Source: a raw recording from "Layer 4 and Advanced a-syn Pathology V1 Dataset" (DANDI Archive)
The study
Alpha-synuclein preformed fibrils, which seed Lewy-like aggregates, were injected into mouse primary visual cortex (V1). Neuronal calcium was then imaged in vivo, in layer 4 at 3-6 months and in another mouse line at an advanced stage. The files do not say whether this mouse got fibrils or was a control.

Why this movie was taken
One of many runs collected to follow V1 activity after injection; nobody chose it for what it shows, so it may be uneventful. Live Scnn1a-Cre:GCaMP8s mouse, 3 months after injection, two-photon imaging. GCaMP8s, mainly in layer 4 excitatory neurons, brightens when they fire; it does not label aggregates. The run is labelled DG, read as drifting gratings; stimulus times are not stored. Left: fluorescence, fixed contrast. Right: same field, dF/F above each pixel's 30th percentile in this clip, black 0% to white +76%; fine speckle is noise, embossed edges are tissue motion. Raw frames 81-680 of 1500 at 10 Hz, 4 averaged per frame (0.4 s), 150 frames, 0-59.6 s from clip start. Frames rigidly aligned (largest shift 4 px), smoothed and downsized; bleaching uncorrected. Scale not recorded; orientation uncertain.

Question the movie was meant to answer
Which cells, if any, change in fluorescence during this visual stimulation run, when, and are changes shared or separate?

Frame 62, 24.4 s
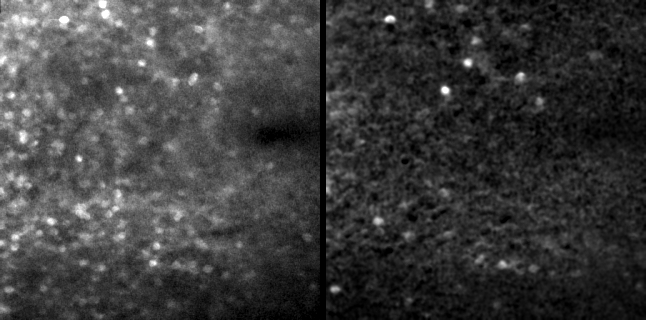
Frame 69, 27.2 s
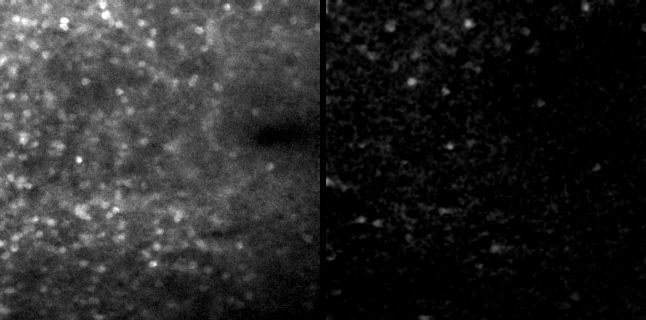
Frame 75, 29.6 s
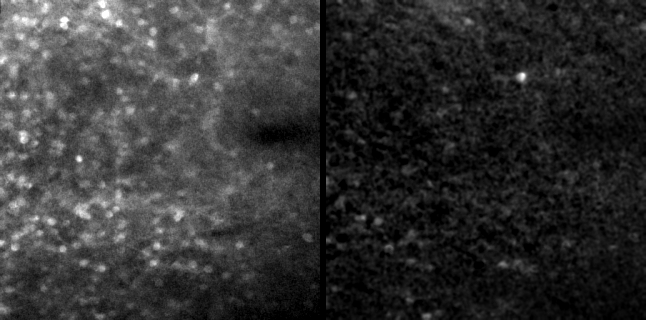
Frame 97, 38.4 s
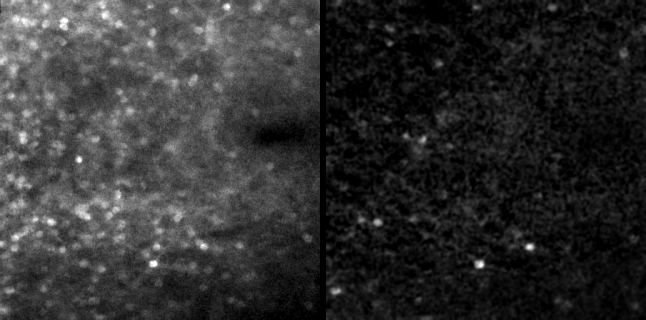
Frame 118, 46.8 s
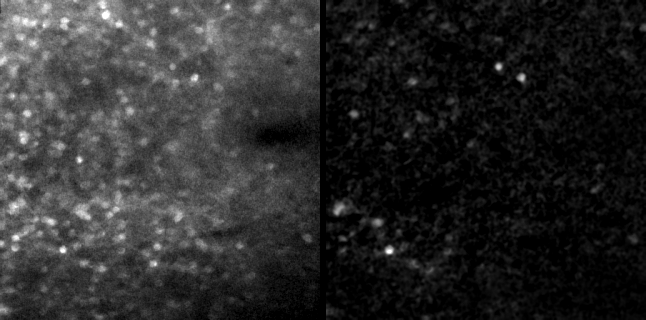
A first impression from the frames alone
Lower-field neurons fire in bouts that repeat about every 16 s, the length of four shared cycles. Frames: the brighter lower-field neuron is strong at 18.4, 34.0, 38.4 and 54.4-56.0 s, and clearly raised at 50.8 s. Its bouts at 34.0 and 38.4 s are therefore matched by 50.8 and 54.4 s. The neighbour flares near 22.0 s and again at 38.4 s, with only a weak trace at 54.4 s. A lower-left neuron raised at 29.6-30.4 s and strong at 46.8 s, and an upper-field neuron bright at 29.6 and 46.8 s, have similar spacing. Inference: a block of about four 4 s gratings may repeat, with the doublets being responses to neighbouring orientations or directions. This would explain why different cells join each shared rise, and is closer to a tuning readout than the notes reached. Against it: the clip covers fewer than four repeats, some bouts do not fit (the upper-field neuron is also raised at 16.8 and 24.4 s, the lower-left one at 50.0 and 58.4 s), and the cells were picked after looking.

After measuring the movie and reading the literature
Two cells repeat at 16 s; the population doesn't detectably
Two neighbouring neurons in mouse visual cortex do tend to fire about 16 seconds apart, but most other neurons in the field show no special repeat at that interval, so one minute of film does not show that a four-step visual stimulus was repeating.

The first reader saw two lower-field neurons firing in bouts about 16 s apart and proposed a repeating block of four 4 s gratings. The decisive tests, a stimulus log and the full 1500 frames, are unavailable, so the stimulus order is untested.

The bouts are real. Cell A peaks at 2.8, 18.8, 30.4, 34.4, 38.4, 50.8 and 54.0 s, and B at 2.0, 18.4, 22.0, 34.4, 38.0, 49.6 and 54.0 s, 4-13 times noise. In these 2 cells 16 s is favoured: autocorrelation 0.37 and 0.48 (p = 0.028 and 0.061), and their cross-correlation stands out at 16 and 32 s (0.37, 0.44, against at most 0.16 at other steps). It survives changes in neuropil correction and removal of the population mean. However, the cells were chosen after looking and are correlated with each other (r = 0.52). Against the neighbouring 4 s steps the excess is not significant in either (p = 0.12), and 12 and 10 other cells of 186 match or exceed them. The reader's two supporting cells fail the bout test (p = 0.33, 0.35), though one passes another measure (p = 0.002).

The population does not show a special 16 s repeat. The field follows a 3.94 s cycle in this movie, and about 4 s in 3 of 5 grating movies. The bout test gives p = 0.52 over 131 cells, with 6 cells at p <= 0.05 and 4.5 expected. Five grating movies pooled give p = 0.65. Two results go the other way: mean 16 s autocorrelation exceeds shuffles (p = 0.041), and 48 of 186 cells exceed 0.3 (p = 0.015). Both weaken with the population mean removed (p = 0.147, 0.07), and 16 s does not exceed 12 and 20 s (p = 0.66). The bout test would find a repeat carried by 20% of cells in 75% of runs, but one carried by 10% in only 35%. A minority repeat therefore remains possible.

There is a hint at 32 s, as eight conditions would give: pooled lag-8 p = 0.0002. But nine and ten steps are also raised and the peak is not sharp (p = 0.12), so drift, detrending or block-shuffled order could explain it. A fixed eight-direction order, with A and B tuned to one orientation, would fit the pair's 16 and 32 s spacing; I give it 15%.

The likeliest reading, an inference, is ordinary: layer 4 cells answer some stimulus steps, as known, and a short excerpt made the spacing look regular. Sequential 4 s eight-direction protocols exist. Nothing bears on fibrils, as the mouse's group is unknown.

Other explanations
1. Eight conditions in a fixed order (32 s set), A and B orientation-tuned so that opposite directions fall 16 s apart: about 15%. For: A-B cross-correlation peaks at 16 and 32 s; lag-8 similarity main p = 0.008, five DG pooled p = 0.0002; 32 s is a local maximum in 5 of 5 DG movies, some by as little as 0.003. Against: lags 9 and 10 are also high (p = 0.0012, 0.0027); sharpness at lag 8 p = 0.12 (0.68 over lags); spontaneous leans the same way (lag 9 p = 0.067), so drift or detrending may cause it; lag 8 not special in the bout test (p = 0.58). Eight conditions shuffled in blocks would fall under the best explanation.
2. Four-condition block as the reader proposed: about 5%. For: the pair and the plain autocorrelation. Against: population tests.
3. Arousal or shared neuropil sets the pair's timing: about 10%. For: A-B r = 0.52; bouts fall on field-wide rises. Against: r stays 0.44 and 16 s timing persists with the population mean removed.
4. Motion, bleaching, averaging or display: about 2%. Compact somata, no repeated frames; four-frame averaging (0.4 s) cannot make a 16 s spacing, and left-panel fluorescence was used rather than the percentile dF/F panel. But the 60 s excerpt, giving under four repeats, can readily make a chance 16 s pattern. Unlisted causes: about 3%.

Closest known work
Nearest: PMC9789112 (opened, passages): mouse V1 layer 2/3 GCaMP6f, 4 s gratings in 8 directions in sequential order. Same: two-photon V1, 4 s stimulus, a fixed order used by some labs. Differs: 10 s grey screen between gratings, layer 2/3, no fibrils, no 16 s repeat.
PMC7092962 (opened, passages): nearly all layer 4 mouse V1 neurons respond to drifting gratings, with varied selectivity. Differs: 16 directions, 6.5 s on and 13 s blank, no fibrils.
PMC8643497 (opened, passages): striatal PFF seeding raises activity and synchrony in somatosensory layer 2/3. Differs: area, layer, no visual stimulus.
PMC5519560 (not opened, abstract): reliable grating-driven neuropil in V1, a lead for the shared rises.
Left as new: nothing biological; only an unproven hint about stimulus order.

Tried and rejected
Matching fields across the two other sessions of mouse 1998: no clear alignment peak (4.4 and 4.0 SD). 
Aligning onsets across movies by raw frame: phases differ (1.9, 2.4, 3.2, 3.65 s). 
Trial-similarity lag test alone: gave p = 0.002 at lag 5 in the spontaneous movie, so single uncorrected lags mislead. Main movie lag 5 p = 0.031 there. 
32 s repeat: not significantly sharp. 
One script failed, rerun in a check.

